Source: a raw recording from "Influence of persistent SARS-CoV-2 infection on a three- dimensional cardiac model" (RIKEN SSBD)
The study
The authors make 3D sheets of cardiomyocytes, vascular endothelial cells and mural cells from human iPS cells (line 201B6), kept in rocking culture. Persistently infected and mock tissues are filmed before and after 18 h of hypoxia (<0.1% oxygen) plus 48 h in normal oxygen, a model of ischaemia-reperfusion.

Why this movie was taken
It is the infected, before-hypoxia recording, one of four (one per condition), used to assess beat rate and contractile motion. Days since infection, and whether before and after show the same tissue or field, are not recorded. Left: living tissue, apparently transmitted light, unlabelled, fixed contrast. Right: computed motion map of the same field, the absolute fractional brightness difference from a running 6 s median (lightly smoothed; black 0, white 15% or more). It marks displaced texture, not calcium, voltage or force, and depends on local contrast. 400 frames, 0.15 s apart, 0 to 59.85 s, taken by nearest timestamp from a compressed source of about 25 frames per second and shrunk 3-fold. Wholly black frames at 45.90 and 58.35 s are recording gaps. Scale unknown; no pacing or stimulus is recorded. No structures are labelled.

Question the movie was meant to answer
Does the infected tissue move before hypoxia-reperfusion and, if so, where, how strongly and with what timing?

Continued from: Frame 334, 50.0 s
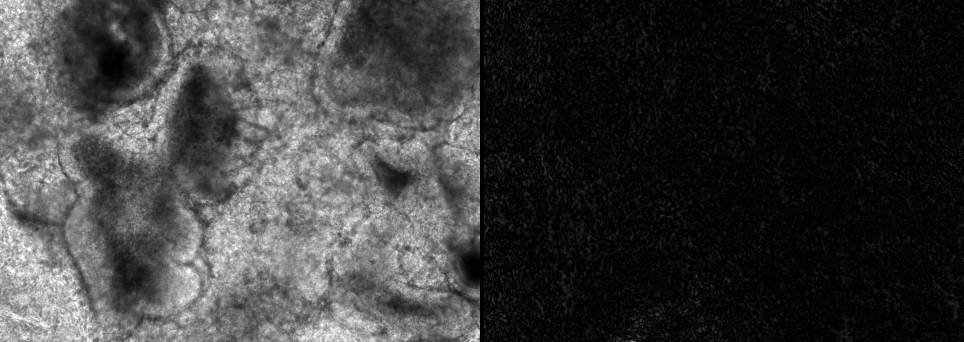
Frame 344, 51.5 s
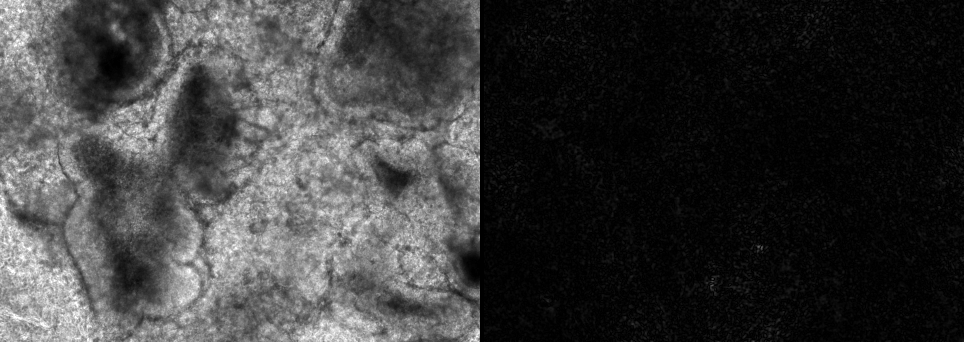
The infected tissue contracts an eighth time, so the weak pull at 50.0 s was a true onset. It follows the seventh by about 5.6 s, a second near-usual interval after the long pause; the mean over seven intervals is about 6.1 s, or 10 beats per minute.

The regional sequence holds. At 50.2 s the sheet beside the forked mass and the opposite edge region are strongly displaced, with a quieter band between them. The sheet around the small dark mass strengthens by 50.4 s and, toward the field's edge, stays the most displaced at 50.7 s. Motion is almost gone by 51.0 s, so the cardiomyocytes probably still clear calcium and release cross-bridges promptly. The clipped map cannot show whether their force is normal.

The two settling patches remain in place at 51.5 s. The tissue there recovers at much the same pace as the sheet around it, so their recurrence probably marks fixed fine texture that makes ordinary residual motion visible longer, not cells or matrix that recoil unusually slowly.

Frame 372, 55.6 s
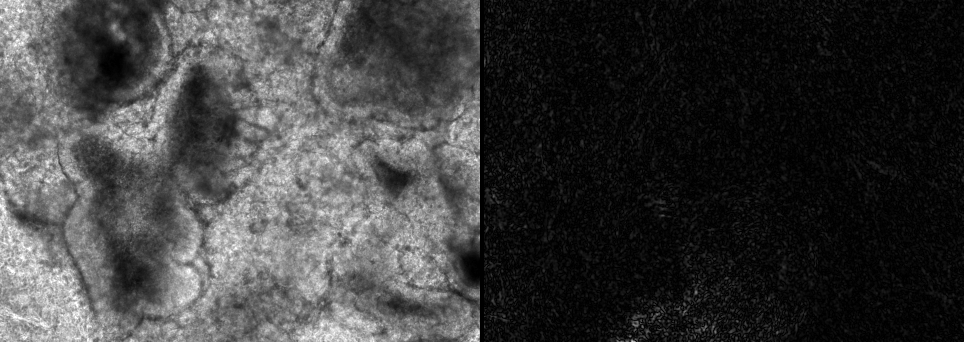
The infected tissue finishes settling after its eighth beat, rests, and is probably starting a ninth at 55.6 s. The two settling patches fade in place at 52.2 s and are gone by 52.8 s. Sheet and masses then hold their positions through 54.9 s, with no sign of an extra beat.

At 55.6 s displacement appears most strongly in the sheet beside the forked mass's base, at the field's edge, as in the first pulls at 44.4 and 50.0 s. This recurrence suggests that the cardiomyocytes there, or just outside the field, shorten first, although high local contrast could exaggerate it. Much fainter signal elsewhere, including an edge of the small dark mass, may be cells being passively tugged before they contract, or a slight whole-tissue shift.

If confirmed, onset follows the eighth by about 5-6 s, a third near-usual interval since the long pause, consistent with one pacemaker having resumed steady firing.

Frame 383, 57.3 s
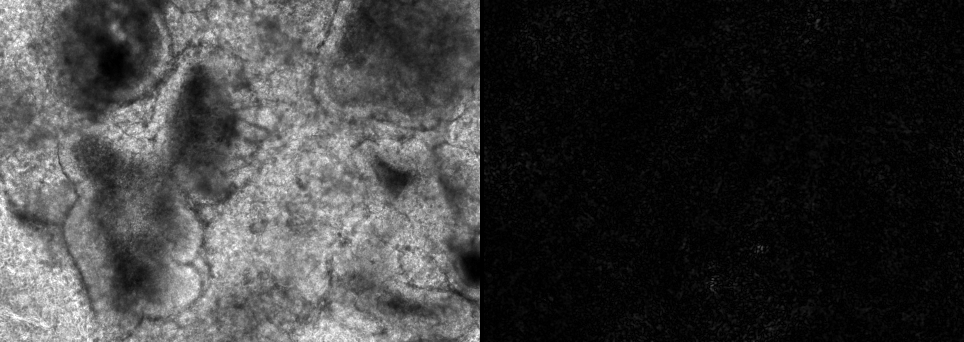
The infected tissue contracts a ninth time, confirming the local pull at 55.6 s as the onset. It follows the eighth by about 5.6 s, a third closely matched interval since the long pause, as expected if one pacemaker has resumed steady firing. The mean over eight intervals is about 6.1 s, or 10 beats per minute, including that pause.

By 56.0 s displacement is strong beside the forked mass and at the opposite edge region; the sheet beyond the small dark mass strengthens by 56.2 s and is the most displaced at 56.4 s. Because only the forked-mass side moved clearly at 55.6 s, it probably leads the opposite edge region. The sheet at that mass's base again contracts in the plane by about 3%, while the sheet around the small dark mass is carried along with slight stretch. Spread of excitation through gap junctions could give this order, but passive pulling probably accounts for much of the late motion.

Most recoil is over by 56.7 s, about 1.1 s after the first pull. The two settling patches again stay in place through 57.3 s, so the slow tail of recoil survives changes in beat interval.

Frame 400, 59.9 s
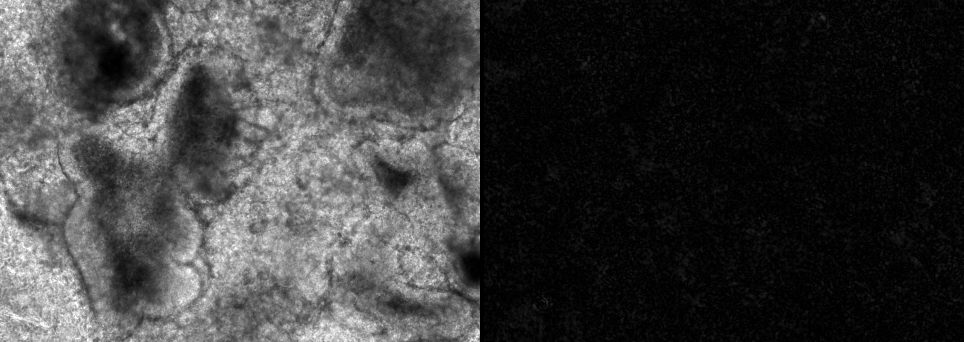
The infected tissue completes its ninth relaxation and ends the recording in diastole. The two settling patches fade in place: both are weaker at 57.8 s, only a trace of one remains at 58.2 s, and neither stands out by 58.5 s. Most of the sheet's recoil takes about 1 s, and a last residue of roughly 5% takes another second or more; the patches show this tail best but do not lag their surroundings. Masses and sheet then hold their positions through 59.9 s, about 4.3 s after the last first pull. At the recent 5.6 s spacing the next beat would fall near 61 s, so this quiet does not indicate another lapse.

Over the minute, the infected tissue beat nine times without recorded pacing, each time by nearly the same amount. Motion was brief and nearly field-wide, led by the forked-mass side and lasting longest around the small dark mass. Clear shortening, however, was confined mainly to the sheet at the forked mass's base, so much of the wider motion may be passive. Enough cardiomyocytes thus remain excitable and contractile before hypoxia. Whether infection altered rate, force or rhythm requires the mock tissue; the effect of hypoxia requires the later recordings.

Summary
This unpaced, infected sheet of iPS-derived cardiomyocytes, endothelial cells and mural cells contracts rhythmically. In cardiomyocytes generally, excitation releases calcium, myosin pulls on actin, and calcium removal allows recoil; gap junctions coordinate neighbours. The movie shows only the mechanical result.

The recording opens as the tissue settles, probably from a beat 1-1.5 s earlier. After about 7 s of quiet it beat nine times, with onsets near 7.1, 12.8, 18.5, 22.8, 29.1, 38.6, 44.4, 50.0 and 55.7 s. Intervals ran from 4.3 s to a pause of 9.5 s, then settled at 5.6-5.8 s. Each beat moved nearly the whole field by nearly the same amount. The sheet beside the forked mass led, with the opposite edge region moving early too, and the sheet around the small dark mass moved longest. The sheet at the forked mass's base lost about 3% of its area in each beat; most other regions were carried along with slight stretch. Just before each beat the whole field shifted slightly toward the forked mass's side. Most recoil finished within about a second, with a small tail over about 2 s. Between beats the tissue returned close to its resting posture, and the movie ended in diastole at 59.9 s. Rings crossing the tissue without deforming it were probably material drifting in the medium.

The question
The movie answers partly. Clearly, the infected tissue moves before hypoxia: nine brief, nearly field-wide movements, about 10 per minute (mean interval 6.1 s), with one pause of 9.5 s and probably an earlier cycle of about 8 s. The regional order is clearest at 13.0-13.5, 38.9-39.5 and 55.6-56.4 s; the pause lies between 29.1 and 38.6 s, and rest is shown at 14.4 and 59.9 s. Onsets are uncertain by about 0.15 s.

Strength is only relative, because the map depends on local contrast, saturates and does not measure force; weak signal in the dense masses need not mean weak contraction. The study's mock recording before hypoxia shows uninfected tissue beating only five times in its minute, 8.6-21 s apart. Slow rhythm and long pauses are therefore not peculiar to the infected tissue, but one recording per condition cannot show whether infection changed the beating. This movie cannot show what hypoxia does.

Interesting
1. *Uneven intervals.* An interval of 4.3 s was followed by 6.3 s, then 9.5 s, before steady 5.6-5.8 s spacing. Pacemaker firing may have varied, or an impulse may have failed to reach this region. I am confident of the timing, not the cause; the mock tissue's longer intervals argue against reading the pause as a viral effect. Voltage or calcium imaging with a multielectrode array, in several mock and infected sheets, would separate these.

2. *A repeatable order with local shortening.* The forked-mass side led despite changing intervals, and only the sheet at that mass's base clearly shortened. The slight shift toward that side before each beat suggests tissue contracting first beyond the field's edge. I am confident of the order and of the local shortening in the plane, less so of conduction, because passive pulling probably explains much of the late motion. Optical mapping of a wider field, pacing from the opposite side and gap-junction block could test it.

3. *A slow tail of recoil.* About 5% of the displacement remained after a second and faded over the next second or more. It stood out in two fixed patches, but these recovered no more slowly than their neighbours, so fine local texture probably makes them visible. Viscoelastic settling or slow final calcium clearance could cause the tail. I am fairly sure it is shared by the sheet, unsure why it occurs. Calcium imaging during relaxation and stiffness measurements would help.

